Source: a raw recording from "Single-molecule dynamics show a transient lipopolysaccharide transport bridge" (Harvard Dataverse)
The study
The authors follow single dye-labelled subunits (LptA, B, C, D or E) of the machine that carries LPS from the inner to the outer membrane in bacteria, inferred to be live Escherichia coli. They use TIRF microscopy, which lights only the side of each cell next to the coverslip.

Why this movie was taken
It is one of several uninduced controls (no arabinose) for cells carrying arabinose-inducible LptC(G153R), a mutant with disrupted binding to LptA; matching movies have the mutant induced. Yellow to white: labelled LptB, the cytoplasmic ATPase of the inner-membrane complex (file name says "jf dye"; tag and exact dye unknown). Blue: cell bodies from one inverted phase-contrast still taken about 20 s earlier, repeated in every frame and possibly slightly offset. 150 frames, 0.10 s apart, 0 to 15.2 s of a 51 s recording; no stimulus. Spot-rich 30.7 µm crop, 0.080 µm per pixel, smoothed, background-subtracted, fixed contrast; no bleach or drift correction. Spots may vanish by bleaching, blinking or leaving the lit zone; some may be dye on the glass.

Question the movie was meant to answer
How do single LptB spots behave over time, and do they move or stay in place, when the mutant LptC is not induced?

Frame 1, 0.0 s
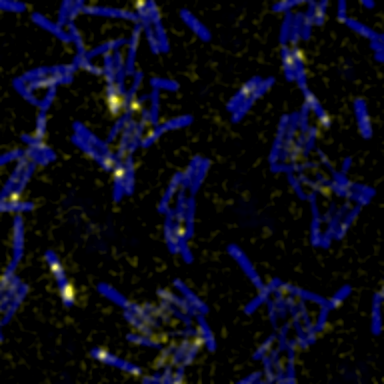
Each rod-shaped cell, presumably E. coli, must keep supplying LPS to the outer leaflet of its outer membrane. From other work, an LptB dimer hydrolyses ATP on the cytoplasmic face of the inner membrane and powers LptF and LptG, which extract LPS and pass it through LptC to a periplasmic bridge of LptA, and on to LptD and LptE in the outer membrane. LptB therefore reports on the inner-membrane end of the machine. A complex joined by the bridge to slow-moving outer-membrane proteins should stay nearly in place, whereas an unbridged one should be freer to diffuse. LptC(G153R), which binds LptA poorly, could shift that balance; here it is uninduced, so this recording sets the baseline, apart from any leaky expression.

At the start, labelled LptB is sparse and uneven: many cells have no distinct spot, while others carry one or two. One isolated cell holds a compact spot toward one end and a brighter, elongated one near the other, which may be several LptB molecules close together or motion during the exposure. The fainter haze over crowded cells could be fast-moving or out-of-focus LptB, or autofluorescence. A single frame cannot separate bridged from diffusing complexes; that depends on whether these spots hold position.

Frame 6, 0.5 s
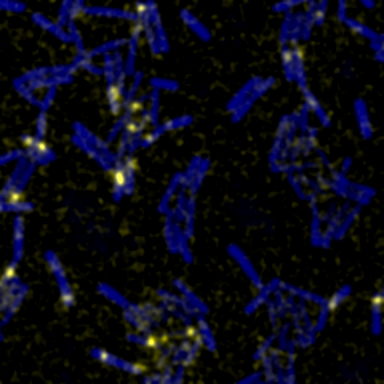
LptB already shows more than one behaviour within half a second. A few molecules hold position: the spot where two cells meet at the left edge stays within about 0.1 µm in every frame, and one in the upper-left cluster does nearly the same. By comparison, the inner-membrane protein TonB, itself confined, roams a region about 0.27 µm in radius within tens of milliseconds (PMC5147803), so these are probably LptB in complexes anchored through the LptA bridge, although dye stuck to the glass would also stay put.

Other LptB is short-lived or mobile. In the isolated cell, one spot is gone by 0.1 s, while the brighter one shrinks, dims by 0.3 s and shifts about 0.5 µm toward the pole, where a weaker, widening spot remains at 0.5 s. That fits bleaching of several dyes together with slow diffusion of what is left. New spots also appear, including one in the upper-left cluster that then persists from about 0.3 s. Bleaching cannot explain these; blinking, entry into the lit zone, or slowing of a mobile molecule could.

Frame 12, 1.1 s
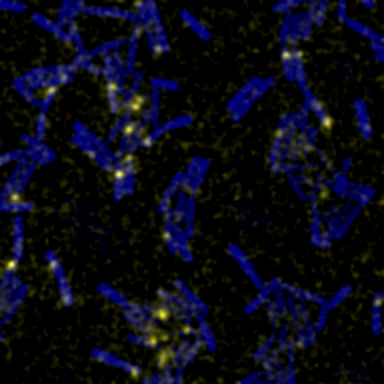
LptB divides further into held and mobile molecules. The left-edge spot where two cells meet has now stayed put for just over a second, and one in the upper-left cluster also persists. This supports anchoring, probably through the LptA bridge, though dye on the glass is still possible.

Just below that left-edge spot, an LptB signal at the junction of a thin cell and a cluster shifts about 0.6 µm toward the thin cell by 1.1 s, passing through intermediate positions. If it is one molecule, it is moving like an unbridged inner-membrane complex.

In the isolated cell, the glow at one pole brightens at 0.8 s and dims, then a spot appears near the opposite end at 1.0 s. A jump of about 3 µm in 0.2 s is too fast for typical membrane diffusion, so this is probably another LptB becoming visible. In the upper-left cluster, the brightest spot fades around 0.7–0.9 s, then returns close to the same place, suggesting blinking or replacement rather than permanent bleaching.

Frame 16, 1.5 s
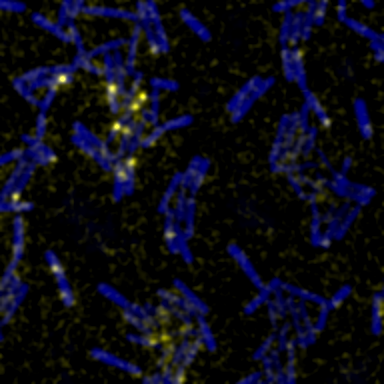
Several LptB molecules stay confined while others appear or disappear beside them, so much of the apparent movement here is turnover of visible molecules. In the middle of the upper-left cluster, LptB seems to shift about 0.8 µm, but the original spot is still present when the new one appears at 1.3 s, and both remain at 1.5 s. They are therefore probably two molecules. The isolated cell fits this too: LptB near one end, after creeping about 0.6 µm inward since 1.0 s, holds its place while the opposite end brightens at 1.4 s, arguing against a pole-to-pole jump.

The left-edge spot has now held for 1.5 s. In the cell pair low in the cluster, one LptB spot stays within about 0.2 µm as it dims, while its neighbour stretches and brightens by 1.3 s, then draws back, suggesting local motion or brief overlap. The LptB that had moved to the thin cell's junction fades by 1.3 s, so its track ends without showing whether it bleached, blinked or left the lit zone.

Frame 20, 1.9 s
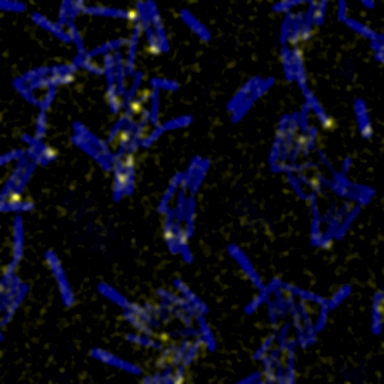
LptB keeps sorting into held and slowly moving molecules, and visible spots still turn over quickly. The left-edge LptB has now stayed in place for 1.9 s. In the upper-left cluster, two neighbouring spots about 1 µm apart stay lit together; one holds while the other creeps about 0.4 µm away from it and dims at 1.9 s, which fits two separate complexes, one firmly anchored, better than one hopping molecule.

Other LptB moves gradually. At a blunt cell end left of that cluster, a spot creeps about 0.5 µm over 0.4 s while brightening, then dims slightly. Lower in the cluster, another shifts by a similar distance, although it is faint at 1.6 s, so its identity is less certain. Such steps are probably slow or hindered membrane diffusion, perhaps by unbridged complexes.

The isolated cell shows LptB at both ends until 1.7 s, brighter near one pole, but neither is visible at 1.8 or 1.9 s. Near-simultaneous loss could be coincidental bleaching or blinking, or movement too fast to resolve; holding position for several frames therefore did not guarantee continued visibility.

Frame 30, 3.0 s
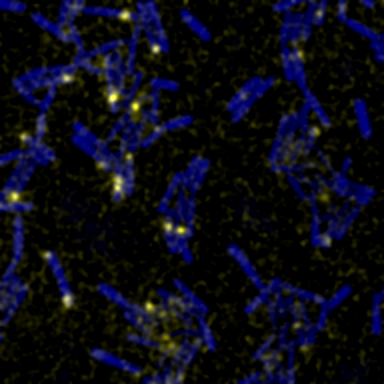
LptB now shows a molecule going from slow movement to a hold. In the central group, one spot that sat at the side of its cell at 1.9 s creeps about 0.7 µm along it by 2.4 s, goes dark at 2.8–2.9 s, and is back at its new place at 3.0 s. Joining a bridged complex would stop it like this, but the gap leaves room for a second molecule.

Held LptB elsewhere remains in place. The left-edge LptB has now stayed put for 3.0 s, as has the compact spot near the middle of the upper-left cluster. Low in that cluster, two LptB spots persist within about 0.5 µm; the one nearer the cell ends brightens at 2.8 s, then resolves into two lobes at 3.0 s, probably because a second molecule becomes visible. Higher up, LptB appears at 2.4 s in a spot stretched along its cell and stays until 3.0 s, suggesting slow, confined motion. A neighbour holds from 2.1 to 2.8 s, then vanishes abruptly, as expected for bleaching or blinking.

In the isolated cell, LptB returns near one pole by 2.6 s, appears at the other at 2.8 s and marks both at 3.0 s. This argues against permanent bleaching of all its dyes earlier; blinking or fast motion with pauses at the poles could explain it.

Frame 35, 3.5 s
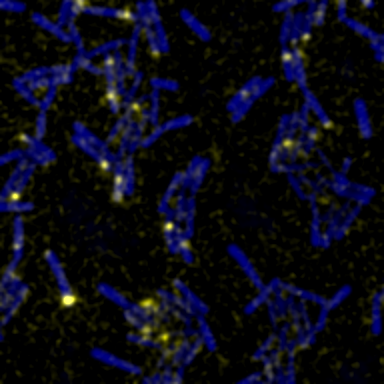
LptB signal builds up at one pole of the isolated cell: the spot stays there throughout, is dimmer and more diffuse at 3.2 s, then brightens strongly and widens across the pole at 3.4 and 3.5 s. More visible LptB there, through arrival or blinking back on, explains this better than one steady molecule; slower motion could also concentrate the light. The opposite pole flickers and is lit alongside it at 3.0 and 3.4 s, so one molecule shuttling between poles cannot explain both signals.

In the central group, one LptB stays in place, dims at 3.4 s and recovers at 3.5 s, consistent with blinking of an anchored complex. Its neighbour blurs and disappears as another spot appears about 1.5 µm away. Both are visible at 3.3 s, favouring turnover over a single jump.

The left-edge LptB has now held for 3.5 s, and the middle one in the upper-left cluster also holds while its brightness fluctuates. Another LptB appears at a thin cell's tip at 3.1 s and remains, adding a candidate confined complex.

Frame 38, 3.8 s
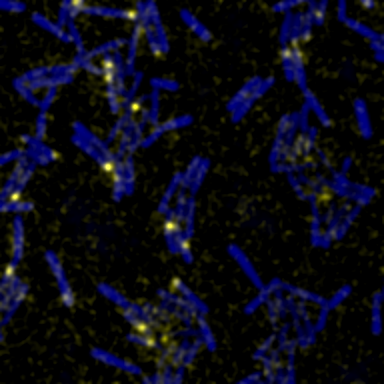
LptB in the isolated cell rapidly loses its polar accumulation: the bright patch broadens and dims at 3.6 s, extends slightly into the cell body at 3.7 s, and by 3.8 s only a faint glow remains. Bleaching or blinking of several dyes explains the stepwise loss, but the spread away from the pole suggests some molecules also moved off, so this cluster was not a stable, anchored one.

The left-edge LptB, the middle one in the upper-left cluster and the brighter one in the central group all hold position through 3.8 s. Low in the upper-left cluster, another disappears at 3.7 s and returns about 0.3 µm away, fitting blinking with local motion or replacement. Higher up, one LptB stays put while signal beside it appears at different points along about 1.5 µm of the cell, either fast diffusion or turnover. The LptB at a thin cell's tip is gone by 3.7 s, so its confinement was brief or simply stopped being visible.

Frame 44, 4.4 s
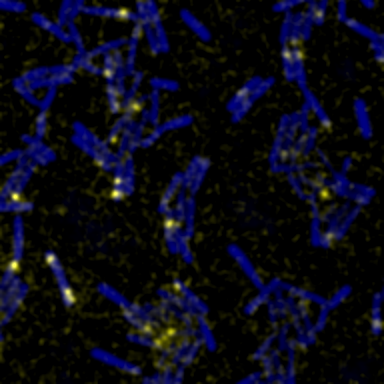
LptB signal returns to the isolated cell's poles: a compact spot flashes on at 3.9 s, is almost gone at 4.0 s, and is bright again at 4.1 s. The opposite pole joins by 4.2 s, and both stay lit through 4.4 s. Repeated recovery within 0.1 s argues against simple bleaching; blinking or fast molecules slowing at the poles are more likely. By 4.4 s one polar signal stretches along the cell, suggesting local motion or two molecules.

Just below the held left-edge LptB, a signal creeps about 0.6 µm toward the thin cell, stalling and dimming at 4.3 s. It again fits slow or hindered diffusion, at the same junction as the earlier track.

Low in the upper-left cluster, LptB appears at a cell end by 4.1 s while another about 1 µm away, dim at 3.8 s and almost dark at 3.9 s, comes back on. Their held neighbour remains until 4.2 s and largely fades by 4.3 s, so it did not supply them by moving. The left-edge, mid-cluster and central-group spots still hold.

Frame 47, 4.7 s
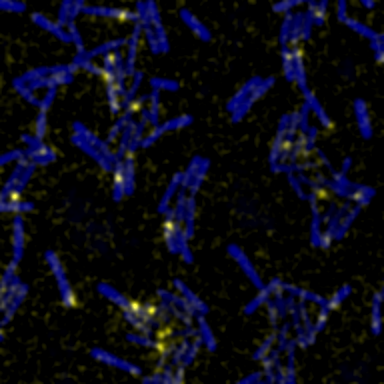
LptB gains two visible molecules in the crowded group beside the isolated cell. Diffuse signal appears near a cell end at 4.6 s and sharpens by 4.7 s into two compact spots about 1.3 µm apart, while an earlier signal nearby fades. Mobile LptB slowing down, perhaps by joining a bridged complex, would sharpen this way, but dyes blinking on partway through an exposure would too, and one frame of confinement cannot show capture.

In the isolated cell, LptB at one pole stays bright through 4.5 s and is gone at 4.6 s. The opposite pole fades, then regains a compact spot at 4.7 s, again unlike stable anchoring. The LptB that crept to the thin cell's junction disappears by 4.5 s, ending another track without a visible destination.

Low in the upper-left cluster, one of the paired spots is lost while the other dims and recovers in place. The left-edge and mid-cluster LptB still hold, and the central-group spot dims and returns nearby, as blinking or local motion predicts.

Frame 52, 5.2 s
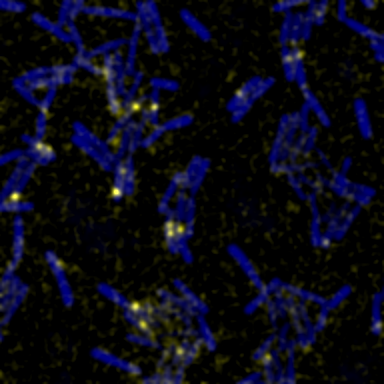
LptB shows both capture-like persistence and rapid loss in the crowded group beside the isolated cell. Of the two spots that had sharpened there, one flickers strongly but stays within about 0.2 µm through 5.2 s, while the other blurs into haze by 5.0 s. Only the first remains a candidate for joining a bridged complex, and blinking could still explain its appearance.

In the central group, LptB holds as the main spot until 5.0 s, when a neighbour emerges just under 1 µm away. By 5.2 s the original signal has two lobes beside it, so more molecules have become visible there.

Low in the upper-left cluster, one LptB fades after 4.8 s as another appears at the cell tip, about 1.5 µm away. Both are faintly visible at 4.9 s, so this is turnover rather than a very fast membrane step.

The isolated cell's polar spot vanishes at 4.8 s, with only weak signal near the other end at 5.2 s. The left-edge and mid-cluster LptB still hold.

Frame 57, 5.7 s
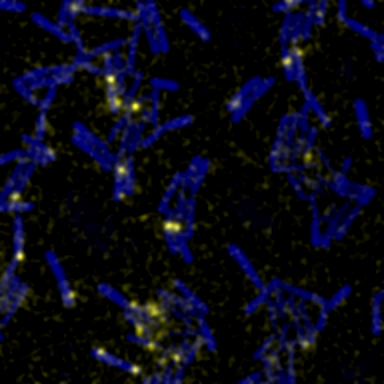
LptB in the upper-left cluster now gives clearer evidence of separate molecules. At its lower end, the cell-tip spot and another about 1.8 µm farther up are both visible at 5.3 s and again at 5.5 s, supporting turnover rather than a jump between them. The tip spot nearly vanishes at 5.4 s, returns in place, then fades, while the other persists.

The left-edge LptB dims at 5.5–5.6 s and recovers at the same site by 5.7 s, consistent with blinking of a fixed complex or fixed dye. The mid-cluster spot holds throughout.

In the crowded group, the capture candidate stays put until it dims strongly at 5.7 s. The neighbour that had blurred into haze at 5.0 s sharpens again at 5.4 s, within about 0.3 µm of its earlier site and about 1.6 µm from the candidate, and remains there, broadening by 5.7 s. LptB therefore went out of view and came back to one place, as a blinking, confined complex would.

The isolated cell's signal switches ends at 5.7 s, but faint light at the receiving pole beforehand favours separate molecules. In the central group, two spots close to about 0.6 µm apart, probably through local motion.

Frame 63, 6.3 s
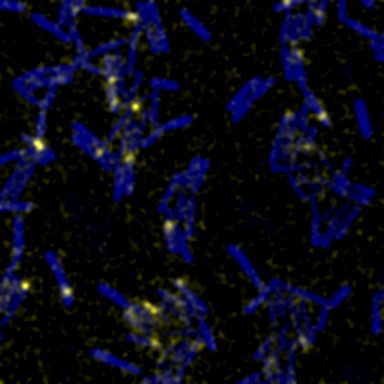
LptB at the longest-watched left-edge site drops out of view: the fixed spot is last seen there at 5.7 s. From 5.8 to 6.1 s a dimmer signal lies about 0.2–0.4 µm to one side and shifts between frames, and by 6.2–6.3 s nothing distinct remains. Either the held complex bleached or blinked off beside a mobile molecule, or it came loose and wandered before being lost; release would speak against dye on glass, but the images cannot choose. The mid-cluster LptB stays put, while a neighbour about 1.6 µm away holds until 6.1 s and then dims sharply.

Elsewhere, diffuse LptB becomes compact. In the isolated cell, haze near one pole condenses from 6.0 s into a spot set in from the tip, then stays within about 0.3 µm. At the edge of the lower-left cluster, a blur sharpens in place by 6.3 s. Slowing of mobile complexes, perhaps by bridging, would look like this, but so would blinking on. In the crowded group the earlier capture candidate is gone, while LptB at the returning site stays lit.

At the blunt cell end, LptB brightens sharply at 6.2 s, about 1 µm from an earlier, dimmer signal; the link between them is uncertain. In the central group, one of the paired spots disappears by 5.9 s while the other holds, confirming two molecules.

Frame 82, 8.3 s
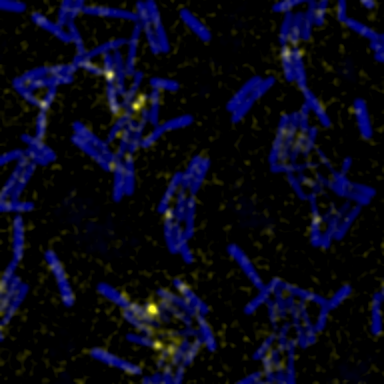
LptB at the returning site in the crowded group keeps its place and gains light. The second lobe beside it is lost, the site dims briefly at 6.9 s, brightens broadly at 7.3 s and stays compact and bright from 7.7 to 8.3 s, all within about 0.3 µm. The gain probably means more visible dyes there: a second complex arriving, or dyes blinking on, since each LptB dimer could carry two labels. A single slowing molecule would also look sharper. The steady position, lit since 5.4 s, fits anchoring but does not prove bridging.

The mid-cluster LptB remains in place, now for more than eight seconds, and a neighbour becomes visible about 0.8 µm away by 8.3 s.

Elsewhere turnover dominates. The isolated cell's spot near the pole is brightest at 7.0 s, fades by 7.2 s, and weak polar signal returns at 8.1 s. LptB at the tip of the cell below the crowded group flickers from 6.6 to 7.7 s and disappears by 8.0 s. The left-edge site stays dark, but LptB appears about 1.2 µm from it at 6.7 s and flickers there. The central-group LptB holds until 7.3 s, dims, and by 8.3 s lies about 0.9 µm along the cell: slow diffusion or replacement.

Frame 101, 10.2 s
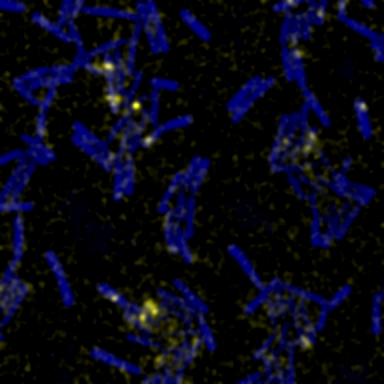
LptB in the crowded group now splits into several signals around a persistent one. The long-held spot loses much of its light between 8.6 and 8.9 s, as a brighter patch appears about 2 µm away. The spot itself stays within about 0.2 µm of its site through 10.2 s, brightening again at times, so one complex probably remained anchored while other dyes there bleached, blinked or moved off. This supports the earlier reading of more than one dye.

The mid-cluster LptB has now held for over ten seconds, although its close neighbour is gone by 8.6 s. Another LptB nearby, where two cells meet, appears by 8.9 s and keeps its place, dimming at 9.9 s. Higher in that cluster, one signal shifts about 0.6 µm from 9.6 to 10.2 s, probably by hindered diffusion.

The isolated cell shows LptB at mid-body and near one pole, both visible at 8.6 and 9.6 s and both gone by 9.9 s; weaker signals flash nearer the other end and the pole at 10.0–10.1 s and are lost by 10.2 s. At the left edge, the site dark since 6.2 s stays dark, while LptB about 1.2 µm away switches on and off within about 0.4 µm until 9.6 s, favouring blinking of one confined molecule over movement away.

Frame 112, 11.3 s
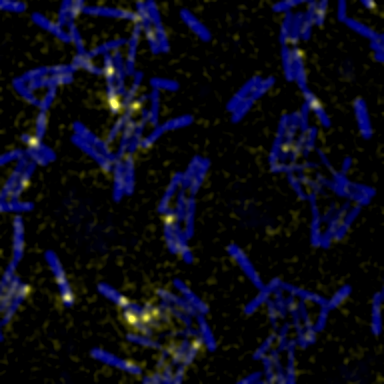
LptB becomes visible again in the isolated cell at both places where it had been lost, near one pole and toward mid-body. Nothing distinct shows until 10.6 s. By 10.8 s both signals are on, about 1.4 µm apart, and both stay through 11.3 s. These are probably two molecules held for half a second. Their joint return may be coincidental blinking, but the cell rocking into the lit zone could also couple them.

At the blunt cell end, LptB appears at 10.6 s, creeps about 0.6 µm in half a second and then stops, a second case of slow movement ending in a hold.

In the crowded group, the long-held LptB is brightest from 10.3 to 11.0 s, then dims without going dark. A second signal about 1.5–2 µm away, faintly present since 10.8 s, strengthens by 11.0 s, and by 11.3 s three spots are resolved. The overlap favours separate molecules over one moving molecule.

In the central group, patchy signal gives way by 10.6 s to one spot that holds its place while flickering, a new candidate for anchoring. The mid-cluster LptB has now held for over eleven seconds.

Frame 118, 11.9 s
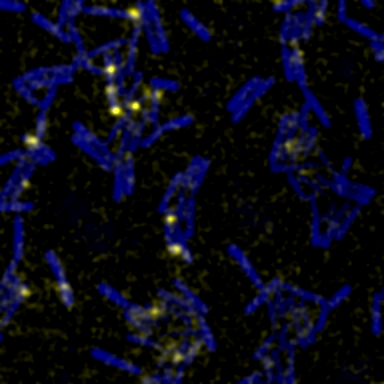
LptB in the crowded group loses its visible cluster stepwise. The brightest spot holds at 11.4 s, then fades by 11.5 s; its neighbour blurs by 11.6 s and merges into haze, and a third, on the adjoining cell, brightens at 11.6 s and is gone by 11.9 s. Only the long-held spot remains. Staggered losses near fixed positions suggest separate complexes bleaching or blinking, though the haze leaves room for mobile LptB.

In the isolated cell, the mid-body signal is lost by 11.4 s while the polar one remains, weakening the idea that cell rocking coupled them. The polar LptB dims, recovers at 11.7–11.8 s, then is replaced by signal about 0.9 µm toward mid-body: a fast step or another molecule.

The central-group candidate has now held for about 1.3 s. New LptB lower in that group appears at 11.7 s, splits into two lobes, then concentrates in one, suggesting two molecules or local diffusion. The mid-cluster LptB still holds. In the cell beside it, a bright LptB creeps about 0.6 µm toward the cell's end from 11.3 to 11.7 s, as slow diffusion would, while two others stay lit farther up the same cell.

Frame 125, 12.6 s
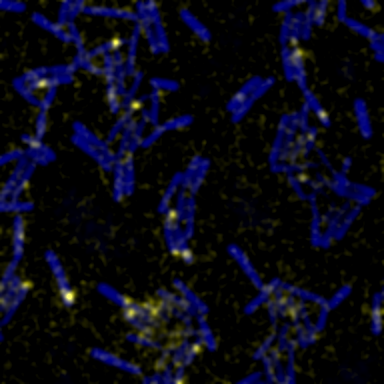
LptB in the isolated cell changes from two visible molecules to one near the pole. Two lobes about 0.7–0.8 µm apart are resolved at 12.0–12.1 s; the one nearer mid-body is lost by 12.2 s, while the other dims at 12.3 s, reappears nearer the tip at 12.4 s and brightens without moving through 12.6 s. The polar lobe was already present before its partner went, so it shifted only about 0.4 µm, as slow or hindered diffusion would allow. Past polar holds here ended quickly, so capture by a bridged complex is only a guess.

In the crowded group, the remaining LptB stays put through 12.5 s as another emerges about 2 µm away. Both are visible together from 12.2 s, so neither supplied the other. By 12.6 s they broaden amid growing haze, suggesting more mobile or out-of-focus LptB.

The central-group candidate fades by 12.2 s; LptB returns about 0.5 µm away at 12.6 s, which could be a loosely confined complex or a replacement. The mid-cluster LptB still holds, while two neighbours fade near their original sites.

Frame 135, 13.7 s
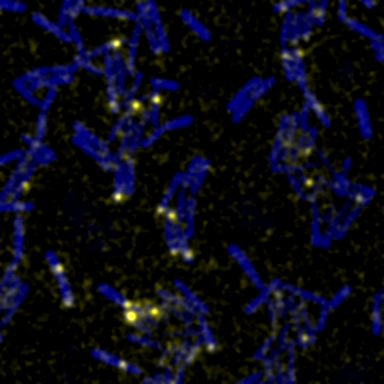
LptB in the isolated cell stays near its pole for about another second, but its light does not. The spot brightens strongly by 12.8 s and stays bright until 13.3 s, creeping about 0.4 µm toward the tip, while a dimmer signal lies less than 1 µm toward mid-body. It drops sharply at 13.4 s, partly recovers at 13.5–13.6 s and is dim again at 13.7 s. Gain and loss at nearly one position suggest several dyes switching on and off there, or a second molecule arriving. From 13.6 s LptB also appears nearly 3 µm away, while the polar signal remains, so these are probably separate molecules. The hold is fairly long for this pole, but capture by a bridged complex remains a guess.

In the crowded group, LptB beside the adjoining cell holds its site. A second spot about 0.8 µm away outshines it at 13.5 s, and both are visible at 13.7 s, favouring two molecules over a hop. The long-held spot about 1.9 µm away has now kept its place for more than eight seconds.

The mid-cluster LptB has now held for over 13 s, and a neighbour about 1.7 µm away flickers in place from 13.0 s. The central-group candidate dims by 13.1 s and recovers in place, again like a blinking, confined complex.

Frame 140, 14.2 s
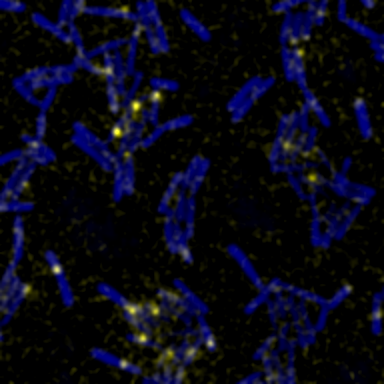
LptB at several fixed sites goes dark and returns, so turnover here looks largely like blinking of confined complexes. In the crowded group, the brightest LptB fades by 13.9 s, then shines at 14.1 s within about 0.2 µm of its old site. Its neighbour about 1.9 µm away holds throughout, lit without a break for almost nine seconds, making it one of the best candidates for a bridged complex.

The isolated cell shows LptB near both ends until 14.1 s, confirming separate molecules. One brightens sharply at 13.9 s and is lost by 14.2 s; the other blurs at 14.0–14.1 s, then sharpens in place, by blinking or brief local motion.

The mid-cluster LptB has now held for over 14 s, and its flickering neighbour returns after a dark gap. Another LptB appears lower in that cluster by 13.9 s and stays put. In the central group, two mid-level spots fade by 14.0 s, while LptB at a cell end persists, dimming at 14.2 s.

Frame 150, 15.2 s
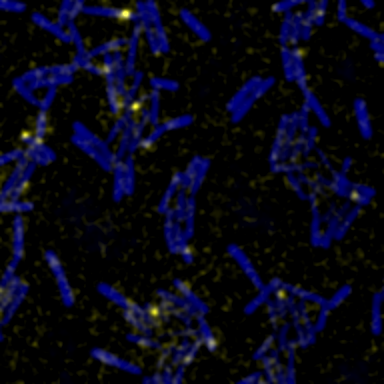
LptB in the upper-left cluster briefly becomes much more visible, then largely goes dark around one persistent molecule. The bright spot lower in that cluster is lost by 14.4 s as another appears about 1 µm away. Nearby sites are lit together by 14.7 s, favouring turnover over a jump, and most fade by 14.9 s. The mid-cluster LptB dims at 14.4–14.5 s, recovers in place and has held for over 15 s: probably a bridge-anchored complex, or dye on the glass.

At the blunt cell end, LptB seems to shift about 0.9 µm by 14.7 s, but both sites are lit at 15.2 s, so at least two molecules are likely. The isolated cell goes dark, lights at two sites about 2–2.5 µm apart at 14.8–15.0 s, then darkens again. In the crowded group, one of the two neighbouring sites fades while the other still holds, now for nearly ten seconds.

Uninduced cells thus show a baseline of a few long-held LptB molecules amid rapid turnover and some hindered motion; bridging itself remains inferred.

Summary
LptB hydrolyses ATP beneath the inner membrane and drives LPS through LptC and the LptA bridge to the outer membrane (known from other work). Bridged complexes should stay nearly fixed, while unbridged ones should diffuse. With the mutant uninduced, labelled LptB was mixed in behaviour throughout.

A few molecules held still: one mid-way up the upper-left cluster in every frame (0–15.2 s), one in the upper-right cluster in almost every frame, one at the left edge until 5.7 s, one in the central group from about 2.4 to 7.4 s, and one in the crowded group from 5.4 s to the end. Each scattered by only about 0.03–0.06 µm, tighter than the confinement radii reported for TonB (0.27 µm) and the outer-membrane receptor FepA (0.18 µm; PMC5147803). Others crept about 0.5–0.9 µm in half a second to a second. In the central group (to about 2.4 s) and at the blunt cell end (10.6–11.1 s), creeping ended in a hold, as capture into a fixed complex would.

Most remaining change was turnover: most spots were followed for three frames or fewer, and several apparent jumps involved two molecules visible together. Spot number fluctuated without steady loss, so this is a steady but flickering baseline.

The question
The movie answers partly. LptB does both: some spots stay in place, some move slowly, and many appear and vanish within about a second. The mid-cluster spot shows holding most clearly. The left-edge spot ends less cleanly: a dimmer, shifting signal lies within 0.4 µm of its site for 0.4 s before it is lost. Evidence for motion is weaker, because crowding, blinking and 0.1 s sampling leave molecular identity uncertain. Bridging is inferred. The mutant's effect cannot be judged from this movie alone. In a rough count, holds of three seconds or more made up 17% of bright detections here, 15% and 19% in two other uninduced movies and 10% in two induced ones. That is the direction weaker anchoring predicts, but holds of one second or more did not follow it, and movies and densities are too few and too varied to conclude.

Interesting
1. Long-held signals could be anchored LptB or dye on glass. All but one of 36 holds of at least one second lay on or within about 0.25 µm of an imaged cell, although nearly two-thirds of the field is farther away, which makes free glass an unlikely source for most. The exception sat in a gap in the crowded group until about 5 s. Several holds still lie at cell margins, so simultaneous membrane labelling and an untagged, dye-treated strain would decide.

2. LptB returns to the same sites after dark gaps. The crowded-group site was lit at 4.6–4.9 s and again from 5.4 s, and a site about 2 µm from the mid-cluster spot lit at 7.5–8.1 s and repeatedly from 11.8 s. This could be blinking of anchored complexes or repeated occupancy of preferred sites. The recurrence is fairly certain, the cause is not. Fixed-cell blinking controls and co-imaged LptD would help.

3. In the isolated cell, signal favours one end: about 63% of bright detections fell in the quarter nearest one pole and 7% in the opposite quarter. This could be retention at that pole, slower diffusion there or one end lying closer to the glass. Confidence is low, with one cell; map positions across many cells against an unrelated inner-membrane protein.

